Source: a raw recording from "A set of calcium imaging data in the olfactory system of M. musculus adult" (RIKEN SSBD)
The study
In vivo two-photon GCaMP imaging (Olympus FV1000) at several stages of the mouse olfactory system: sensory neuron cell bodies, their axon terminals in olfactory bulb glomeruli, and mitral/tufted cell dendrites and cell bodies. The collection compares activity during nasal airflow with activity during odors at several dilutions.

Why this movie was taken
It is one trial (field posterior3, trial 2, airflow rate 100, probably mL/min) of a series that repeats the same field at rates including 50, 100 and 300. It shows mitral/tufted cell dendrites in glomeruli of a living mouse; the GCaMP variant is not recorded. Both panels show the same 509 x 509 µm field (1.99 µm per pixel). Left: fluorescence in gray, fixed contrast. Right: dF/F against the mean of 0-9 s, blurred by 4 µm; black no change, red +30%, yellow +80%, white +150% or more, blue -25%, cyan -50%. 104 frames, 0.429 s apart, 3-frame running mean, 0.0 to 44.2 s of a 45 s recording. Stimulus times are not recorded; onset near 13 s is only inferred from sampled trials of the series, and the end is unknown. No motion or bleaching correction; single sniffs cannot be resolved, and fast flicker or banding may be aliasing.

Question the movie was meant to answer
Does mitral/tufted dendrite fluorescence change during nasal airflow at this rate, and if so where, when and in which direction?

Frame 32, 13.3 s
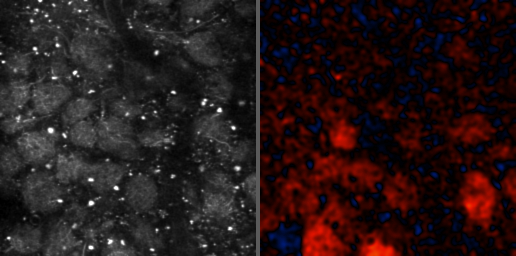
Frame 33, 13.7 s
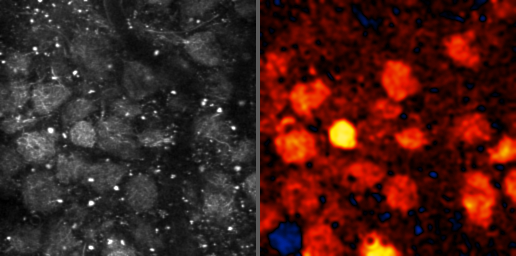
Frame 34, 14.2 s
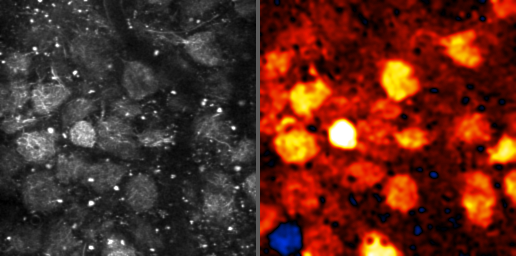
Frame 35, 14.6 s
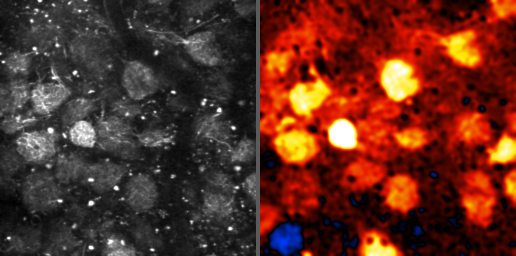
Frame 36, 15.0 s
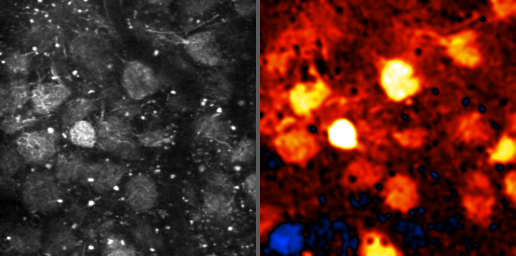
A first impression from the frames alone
One glomerulus is suppressed from the same moment the others are excited, stays flat near -20%, and loses its own fluctuations. Frames: this whole territory starts down within one frame of the population excitation, reaches about -18 to -20% by about 15-16 s, and stays there to about 24 s while excitation around it falls several-fold. It returns to baseline by 27.0 s. Before flow it wandered both up and down (raised at 3.4 s, low at 2.1 and 8.6 s); during flow it is almost constant. The notes report the same suppression in five other trials. Inference: a flat plateau while its possible inhibitory sources adapt suggests a floor, with ongoing activity silenced, or an inhibitory or lost-input signal that does not adapt. The strongest suppression lies roughly 200 µm from the most excited tuft, so it is not simply a nearest-neighbour surround. It could be a sparse lateral connection or a receptor type whose ongoing input is reduced by flow.

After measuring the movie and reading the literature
Airflow flattens one glomerulus's ongoing activity
In six of six recordings from one mouse field, airflow through the nose dimmed one cluster of olfactory output-neuron dendrites to a flat level and removed its measurable fluctuations for about ten seconds, after which it rebounded above its starting brightness.

Two limits come first. Spikes, sensory terminals and inhibitory block were not available, so silence and mechanism are untested. And one test I had relied on, constant absolute brightness of the plateau, is not decisive: brightness varies less in flow than before it (CV 2.4% against 4.2%), but p=0.087 with six trials, and another, non-floor territory shows the same pattern.

What is seen is clear. Most mitral/tufted tufts in this field brighten for a few seconds when airflow starts. One glomerulus in the lower-left corner does the opposite. It falls to about -30% (the reader's -20% probably includes detector offset), stays flat to about 24 s, crosses baseline at 27 s and overshoots by about 19%. The same happens in all five other trials opened, 6 of 6 in total, at rates 50 (one trial), 100 (three) and 300 (two).

Its own fluctuations disappear in 6 of 6 trials. Signal shared between its two halves is 0.11-0.41% in the plateau, against medians of 3.2-8.2% outside flow, and none of 31 comparison windows per trial is as quiet. Among 12 other territories, only 3 of 72 plateau windows fall below 0.5%, all in territories that fluctuate little anyway. Frame averaging applies equally in and out of flow, and clipping, drift, focus and dimming are ruled out or very unlikely.

The plateau stays level while excited tufts adapt several-fold, and depth is similar at 300, where excitation persists better; a small rate effect is not excluded. The best reading is an effective floor: activity drops below what the indicator shows. I put this at 0.75.

The original reading needs narrowing. This is the deepest suppressed territory, not the only one. Others dip late at 50 and 100 and mostly not at 300, and loss of fluctuation is partly general. A local surround is not excluded, because excited territory lies closer than the hottest tuft. And a floor cannot show that the suppressing signal does not adapt, only that it stays strong enough.

The nearest paper opened, PMC8059884, found that suppressed mitral/tufted calcium under odor nearly always came with reduced glutamate, which favours lost drive. Sparse, distance-independent inhibition is also documented (PMC6367436). What is left as new is the airflow-evoked floor with lost fluctuation and rebound in one identified glomerulus of one mouse. Iwata 2017, the probable source, and Economo 2016 could not be read, so novelty is capped.

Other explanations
1) Graded, unsaturated lateral inhibition. For: begins within about a frame of population excitation in 4 of 6 trials. Against: depth does not track excitation through the plateau (6 of 6, changes of at most 0.018) and fluctuations vanish (6 of 6). About 0.12 for the plateau.
2) Saturated inhibition. Compatible. Excited territory is as close as 82 um (weak, brief) and about 190 um (strong); a small excited patch touches the bottom edge about 56 um away (picture). So a local surround is not excluded. About 0.35 as mechanism.
3) Reduced excitatory drive (receptor inhibited by flow, disrupted breathing-driven input, or silenced tufted-cell drive). For: plateau lasts as long as the inferred flow; published calcium suppression usually accompanies lower glutamate. Against: nothing here tests it. About 0.5.
4) Steady strong inhibition with residual unmodulated activity, so a plateau but not a floor. Not excluded; GCaMP cannot separate it from silence.
5) Optical or haemodynamic dimming, focus or drift. Against: sharp border, rising ring, stable puncta, lost fluctuation, overshoot. Under 0.03.
6) Processing. The 3-frame mean reduces fluctuation equally in and out of flow, so it cannot create the difference; it can blur onset by about a frame. Black clipping rejected.
7) Aliased breathing as source of the fluctuation. Not excluded. Pre-flow fluctuation is confined to this territory in correlation maps, but glomerulus-specific breathing phase is possible; flow abolishing breathing drive would then fit rival 3.

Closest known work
Nearest opened: PMC8059884 (keyword passages). Same: sparse suppression of mitral/tufted dendrites below baseline. Differs: odor stimuli; suppressed calcium nearly always came with reduced glutamate. What is left as new: airflow without a named odor, lost fluctuation, similar depth across rates, rebound.
- PMC11908152 (passages): odor-suppressed mitral/tufted glomeruli, suppression growing with excitation; differs in being graded and awake. Cites Economo 2016 as finding excitation a poor predictor of amount of suppression.
- PMC6474342 Economo 2016 (tried, not in open collection): probably the closest conceptual match, known only by citation.
- PMC6367436 (passages): strong lateral inhibition sparse and unrelated to distance up to 1 mm; optogenetic, spikes.
- PMC3027679 (passages): rat units under deodorised air at several flow rates, including suppressive respiration-locked and null classes; no glomerular identity.
- PMC13116878 (passages and a section): basal, partly airflow-driven glomerular activity permits graded decreases; awake.
- PMC7378796 (passages): sniff-locking, cites Iwata 2017.
- PMC4219419 (passages): slow mitral dynamics under odor; less close.

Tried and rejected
- First registration failed on a library argument; redone.
- Constant absolute floor brightness as proof: demoted. p=0.087, and a non-floor territory shows the same. My first draft leaned on it.
- Excited territory at the left edge about 70 um away: withdrawn as strong evidence. Its huge dF/F comes from near-black baseline (0.4-1.0 rising to 5-7 units, against 40-48 rising to 170-199 in the hottest tuft).
- 'Only one suppressed glomerulus': rejected. 'All others excited': true only for the first seconds.
- 'About 200 um from the hottest tuft, so no neighbour surround': not sound; closer excited territory exists.
- Onset: 300_2 was already drifting down by frame 28 and 50_3 dipped at frame 31, within pre-flow wandering. No lead is claimed.
- Fluctuation loss is partly general: median late-flow/pre ratio in fluctuating tiles is 0.43-0.87, and a few other suppressed tiles reach 0.13-0.19 at 50 and 100. On the stricter half-sharing test, UL, 'a' and 'b' fall below their own comparison windows in 2, 3 and 2 of 6 trials, but stay above 1%.
- Not pursued: neighbour at (66,236) is suppressed about -0.18 only at 300 and stays low to the end.

